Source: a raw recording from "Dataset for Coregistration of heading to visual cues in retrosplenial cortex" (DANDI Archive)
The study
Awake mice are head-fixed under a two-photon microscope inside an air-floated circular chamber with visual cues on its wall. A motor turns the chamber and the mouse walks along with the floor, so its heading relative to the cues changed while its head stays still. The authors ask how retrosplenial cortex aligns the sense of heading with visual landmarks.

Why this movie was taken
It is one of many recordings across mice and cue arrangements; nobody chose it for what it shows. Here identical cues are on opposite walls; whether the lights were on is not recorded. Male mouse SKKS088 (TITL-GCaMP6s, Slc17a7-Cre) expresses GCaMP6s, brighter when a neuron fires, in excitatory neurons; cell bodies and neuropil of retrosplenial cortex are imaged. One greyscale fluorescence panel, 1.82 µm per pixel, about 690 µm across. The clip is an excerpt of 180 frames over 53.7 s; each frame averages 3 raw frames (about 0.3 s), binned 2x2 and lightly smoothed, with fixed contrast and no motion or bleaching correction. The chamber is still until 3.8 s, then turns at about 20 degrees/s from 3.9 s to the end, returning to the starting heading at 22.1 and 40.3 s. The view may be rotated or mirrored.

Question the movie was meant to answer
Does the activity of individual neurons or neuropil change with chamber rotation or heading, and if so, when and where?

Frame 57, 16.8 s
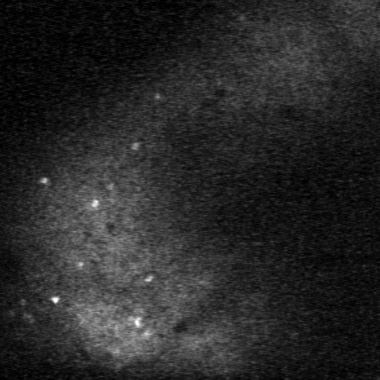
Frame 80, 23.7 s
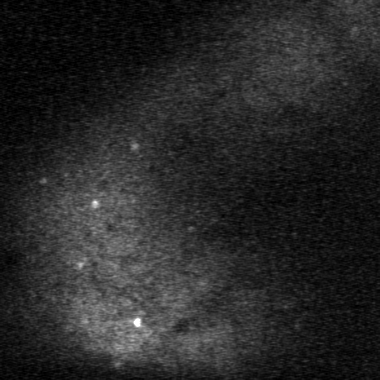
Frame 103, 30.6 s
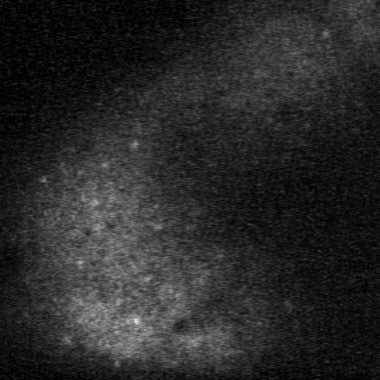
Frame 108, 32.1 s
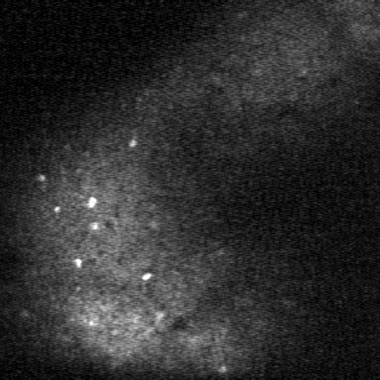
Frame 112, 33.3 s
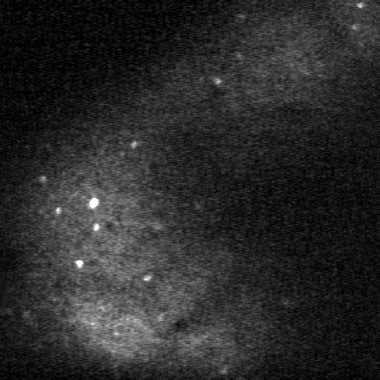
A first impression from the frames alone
Nearly the same small set of neurons returns in four separate shared bursts. Seen: the frames at 15.3, 32.1, 39.6 and 53.7 s show largely the same cells lit together, including sparse cells at opposite borders of the bright tissue. Many other cells that fire alone at other times do not join, and the lower soma takes part only in the first burst. Inference: this looks like a recurring assembly with fixed membership rather than a generic rise in excitability. The notes describe each burst but do not stress that membership repeats. Caveat: each burst lies close to a tissue displacement, so one repeated focal plane could reveal the same cells. Against that, several stay bright after the tissue has returned.

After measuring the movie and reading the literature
A small core of cells shares four bursts
Nine of 119 active spots in one mouse's retrosplenial cortex brightened in all four shared bursts of one 54-second clip, far more than chance; each burst came with a small shift of the brain image, but what drove the cells is untested.

The tests that matter most for cause could not be run, or came out against my first reading. No running, video, pupil or depth signal is available. Outside the four bursts, image displacement does not significantly predict onsets (p=0.10 for all cells, 0.16 for members), and members join smaller displacements no more than other cells do (p=0.23). In overlapping tissue of rec_16005527 the core as a group is not significant (p=0.11, 0.08).

What is seen is a recurring core. Of 119 active spots, nine rise in all four bursts, against 1.0 expected when each cell keeps its activity and each burst its size; 13 rise in at least three, against 6.8. Chosen by two bursts, cells join the other two at 0.62-0.90, against 0.20-0.29 for activity-matched cells, in all six splits. They lie up to 671 µm apart. But the nine are only 32-45% of each burst, bursts 1 and 3 overlap at chance, burst 4 is at the synchrony limit, and the lower soma did not join burst 1. 'Nearly the same set' should read 'a shared core'.

A focus artefact is unlikely as the whole story but not excluded. Members are lit mostly at displacements of 1.4-2.5 px in one direction, and in bursts 2 and 3 most are lit at the peak. Yet in burst 1 only 2 of 12 are lit at the peak, their level doubles while displacement is steady, and 8 of 12, 11 of 13 and 8 of 10 remain raised after the tissue returns. Six of 119 recur in all three testable bursts on those returned frames alone. Frame averaging and excerpting could not invent distant shared members, though the excerpt limits how general the result is.

My best account is a shared movement- or arousal-linked drive (45%): all four bursts come with a displacement, and onsets follow displacement speed in four of five other movies. Wiring (15%), another input (13%), heading (12%) and focus (10%) remain. Heading is weak: passes at 23 and 50 s were quiet, although 41 s was intermediate.

Re-use of cells across shared events is significant in two of five other movies. The passages I read of the source paper do not discuss shared bursts. The nearest opened paper, PMC7438634, already shows that about a quarter of retrosplenial excitatory cells rise with running. What is left is a count of re-joining cells in one 54-second clip of one mouse.

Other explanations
1. Assembly bound by its own connections (about 15%). For: held-out recurrence in 6 of 6 splits; correlation outside bursts; scattered cells. Against: bursts 1 and 3 overlap at chance, membership is graded, all four bursts come with displacement, and the group is not significant in the second recording. Recurrence cannot by itself separate wiring from shared input.

2. Focal-plane shift revealing the same cells (about 10% as main cause). For: members are lit in nearly every frame displaced by 1.4-2.5 px in y, all in the same direction; in bursts 2 and 3 most are lit at peak displacement (13 of 13, 7 of 10), so timing there cannot exclude it; at return, 4 of 12, 2 of 13 and 2 of 10 have faded. Against: in bursts 1 and 4 only 2 of 12 and 6 of 13 are lit at the peak; at similar displacement (1.6-1.8 px) in burst 1 the member mean rises from 25 to 54 over three frames; after return 8 of 12, 11 of 13 and 8 of 10 are still raised; the upper soma stays near 100 from 33 to 42 s. Texture similarity in most lit frames is normal (0.61-0.66, median 0.63; 0.53-0.59 near the largest shifts). Axial position was never measured, and amplitudes may well be affected.

3. Heading or landmark tuning (about 12%). For: modulo 180 degrees bursts fall at 85, 71, 41 and 106 degrees. Against: resultant 0.71, null 95% 0.85; passes near the same angles at 22.8-23.1 and 50.1 s gave levels 16-24 vs 67 at 32.1 s, though 41.1 s gave 41. Only four bursts.

4. Some other shared input, such as sound, motor or air disturbance (about 13%): untested.

5. Simply the most active cells (about 5%): against, activity-matched nulls in checks.

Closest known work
Nearest opened: PMC7438634. Same: two-photon, mouse retrosplenial CaMKII cells, movement-linked subset (25.9% positively, 17.1% negatively correlated with run speed in darkness). Different: running measured, per-cell correlation, no membership of discrete bursts. Left as new: only the count of cells re-joining four bursts in one clip.
PMC8376248 (opened): visual-cortex ensembles, stable ones keeping most neurons up to 46 days, circular-shift surrogates. Same idea of recurring membership; other area, far longer data.
PMC5557927 (passages opened): retrosplenial cells firing in place sequences during head-fixed locomotion; not shared bursts.
Abstract only: PMC6450901, strongly and weakly population-coupled cells in rat motor cortex; PMC10238096, arousal/movement signals in neuromodulatory axons across dorsal cortex; PMC7318612, axial motion artefacts with motor behaviour.

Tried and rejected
A check failed on a registration option; replaced in a check. The first spot detector missed the named bright cells, so it was redone. The member correlations of 0.44 (all frames), 0.30 (displaced frames dropped) and 0.29 (displacement regressed) in a check are partly circular, because members were chosen by the bursts; I now rely on the held-out test. Heading locking: not supported. Displacement coupling outside bursts: not supported. Replication in overlapping tissue: not significant for the group.
Could not be run: axial position, movement or pupil, full recording.
Processing: no identical successive frames, so no repeats. Averaging three raw frames to 0.3 s cannot create distant shared members but blurs order within a burst and smears displaced frames. Clipping at 255 (62-118 pixels in burst frames) limits amplitudes. The excerpt is 540 of 7,550 raw frames and the windows came from the reader's claim, so how often the core returns is unknown.

